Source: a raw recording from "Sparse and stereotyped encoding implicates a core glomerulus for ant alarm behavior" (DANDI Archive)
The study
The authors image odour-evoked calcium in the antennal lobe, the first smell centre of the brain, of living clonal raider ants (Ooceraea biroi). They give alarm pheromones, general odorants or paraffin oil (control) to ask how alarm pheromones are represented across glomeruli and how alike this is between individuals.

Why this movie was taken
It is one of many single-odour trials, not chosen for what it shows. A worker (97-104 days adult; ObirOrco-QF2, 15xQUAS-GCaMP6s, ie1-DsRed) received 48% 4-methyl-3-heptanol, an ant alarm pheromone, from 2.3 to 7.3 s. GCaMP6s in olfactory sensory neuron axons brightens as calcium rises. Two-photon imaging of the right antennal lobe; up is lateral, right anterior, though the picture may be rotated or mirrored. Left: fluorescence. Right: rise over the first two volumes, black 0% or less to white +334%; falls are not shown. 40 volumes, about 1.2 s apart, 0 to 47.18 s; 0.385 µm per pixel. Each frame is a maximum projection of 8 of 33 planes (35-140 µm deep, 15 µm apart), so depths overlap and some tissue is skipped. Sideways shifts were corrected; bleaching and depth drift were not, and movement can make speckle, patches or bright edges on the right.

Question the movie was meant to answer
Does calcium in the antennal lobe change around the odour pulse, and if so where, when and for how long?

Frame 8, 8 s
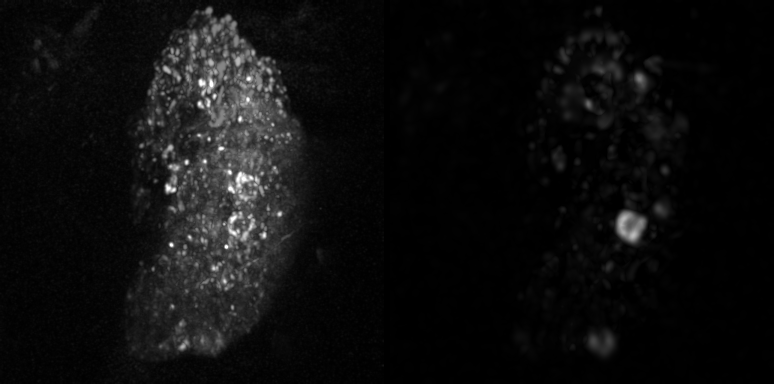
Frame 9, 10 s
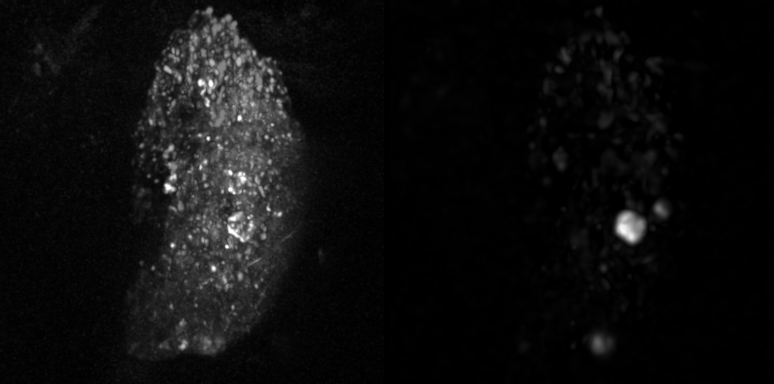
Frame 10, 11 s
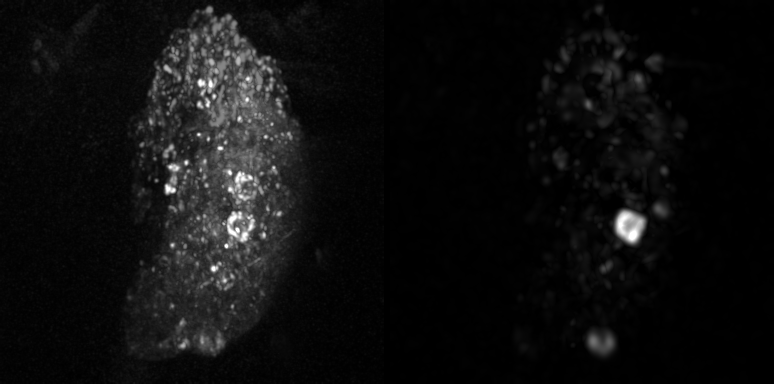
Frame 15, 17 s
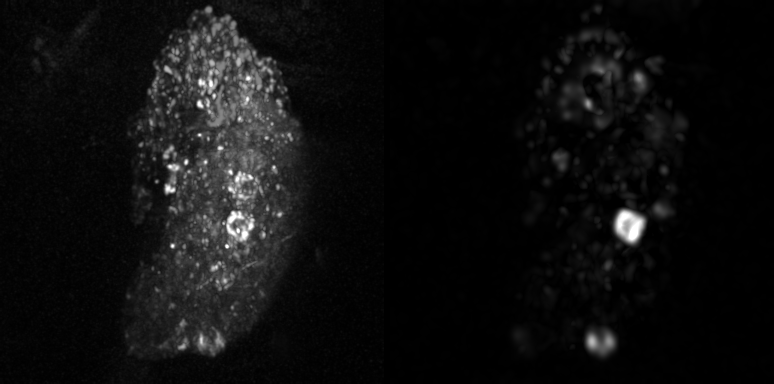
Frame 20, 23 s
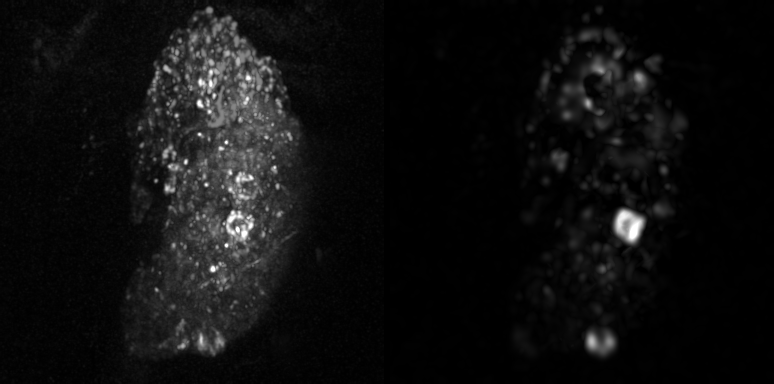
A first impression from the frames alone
Sensory input to one glomerulus starts at the nominal pulse end and stays raised about 40 s later. Seen: a faint halo near 7.2 s becomes a bright ring by 8.4 s, holds a plateau from about 11 to 19 s, and is still at about a third of it at 47 s, across several depth positions. Known: GCaMP6s usually decays over one to a few seconds, so the indicator alone should not sustain this. Inference: odour lingers in the air, the cuticle or the antennal lymph, or the receptor neurons keep firing, or their terminals hold calcium after spiking ends. A long-lasting alarm input could keep a colony member alert, but a 48% dose makes residual odour a strong alternative.

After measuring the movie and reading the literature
Ant smell signal outlasts a short alarm-pheromone pulse
In 3 of 4 trials (2 of 3 ants) one spot in the ant's smell centre lit up near the listed end of a 5-second alarm-pheromone puff and took about half a minute to fade by half; the late start is probably delivery delay, and whether the tail is leftover odour or lasting nerve activity is untested.

What is not tested comes first: nothing here measures when the odour reached or left the antenna, or whether the neurons still fired, and no paraffin trial of this ant was available. The cause of the long signal is therefore open.

What is seen is firm. A round glomerulus in the middle of the lobe jumps at frame 8 (8.5 s), just after the listed pulse end at 7.3 s. It is near maximum to about 20 s, at half by 31-37 s depending on the readout, and at 21-34% at the end. The fluorescence panel agrees with the dF/F panel, so this is not a baseline trick. The earlier halo is no larger than speckle.

The long tail is clear in 3 of 4 trials of this odour, from 2 of 3 ants; a third ant has one small, weak spot. The level of about a third at 47 s is clear only in the first ant, in 2 of 2 trials. A blind grid of discs finds rises still up at 30-40 s in all four trials (13, 16, 5 and 2 discs) and in 0 of 331 discs of the one paraffin movie, from another ant. In the first ant, 3% of a different alarm odour leaves this place silent but drives a neighbour that hardly fades. Persistence is not special to this glomerulus or this dose.

Projection and display cannot create the spot, but they shape it: the plateau is partly clipped, only 8 of 33 planes are kept, and a movement step at 31-35 s cuts through the fall.

The late start is probably delivery time. The strongest spot starts at frame 8 or 9 in 3 of 4 trials, and the group's methods describe a delay and a baseline of frames 1-5. Against this, two weak patches in the third ant start at frames 5 and 7.

For the tail I favour slowly clearing odour, at 55%. If so, weaker spots should fade sooner. Of six comparisons, four agree in both panels and only one is large in all readouts; an apparently fast spot in the third ant proved mostly bleaching. Slow receptor shut-off, known in Drosophila, and retained calcium or indicator remain possible.

The source paper could not be opened. The nearest paper read, PMC11265976, reuses these data and by its caption plots such time courses. What is left as new is small: timing of single trials, without a cause. An odour detector at the antenna with spikes and calcium would decide.

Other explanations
1. Receptor-specific slow shut-off after the odour has gone, ~20%. For: Drosophila Or42b/ab1A fires for minutes after 0.5 s of some odorants; persistence differs by odour and glomerulus here. Against: no spikes or odour measured; differences may follow response strength. 2. Terminal calcium retention or slow/saturated GCaMP6s without firing, ~20%. For: very large signal, partly clipped plateau. Against: one weak ant B spot falls by about 18-22 s in both panels, but it is only ~17-57% high, so it does not exclude slow decay of a large load. 3. Drift, bleaching or projection artefact as the whole effect, ~3%. Against: round spot, left panel agrees, same place in replicate, 0 of 331 paraffin discs. For part of it: a step at 31-35 s and clipping do distort the shape. 4. True neural latency of ~6 s, ~5%: onset clusters by trial set-up, not excluded without arrival time.

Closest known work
Nearest: PMC11265976 (opened): same group, line, odour, dose and reused data; plots glomerular time courses and notes slower decline of the PGb 3-hexanone response with age. Left over here: onset and half-off numbers for single 4-methyl-3-heptanol trials, and the contrast with 6-methyl-5-hepten-2-one; no cause. PMC4735300 (opened, passages): Drosophila receptor-specific firing for minutes after 0.5 s; spikes, not terminals. PMC5960692 (opened, passages): Drosophila ORN axon calcium with PID-checked pulses; some prolonged responses, most fall rapidly and reach baseline within 20 s. PMC9941220 (opened, passages): 4-methyl-3-heptanol as O. biroi alarm pheromone; behaviour only. PMC3499765 (opened, passages): receptor type shapes OSN time course; no half-minute tail found.

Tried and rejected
Went against my reading: (1) ant C lower spot 'gone by ~24 s' is largely the dF/F floor under bleaching (whole picture 31.5 to 22.9); its ratio half-off is 36.3 s. Withdrawn. (2) Main (209,270): half-off 41.1 s in dF/F but 20.6 s in ratio; replicate (268,222): 33.9 vs 46.0 s. No support for sensitivity ordering. (3) Main (343,203) falls earlier in dF/F and ratio but not in raw (32.7 vs 31.5 s). (4) Ant C patches start at frames 5 and 7. (5) Replicate (268,222) starts at frame 9-10. (6) A paraffin spot (180,169) starts at 8.5 s in dF/F (19%, half-off 38.7 s); the ratio panel shows only 5% and no such onset. (7) 6-methyl-5-hepten-2-one onset is 10.9 s in dF/F but frame 6-7 in the left panel. Rejected: whole-field brightening; halo at 7.2 s as onset; any single decay constant; naming the glomerulus PGb or PGa. 'Indicator kinetics alone cannot explain it' is withdrawn as too strong.

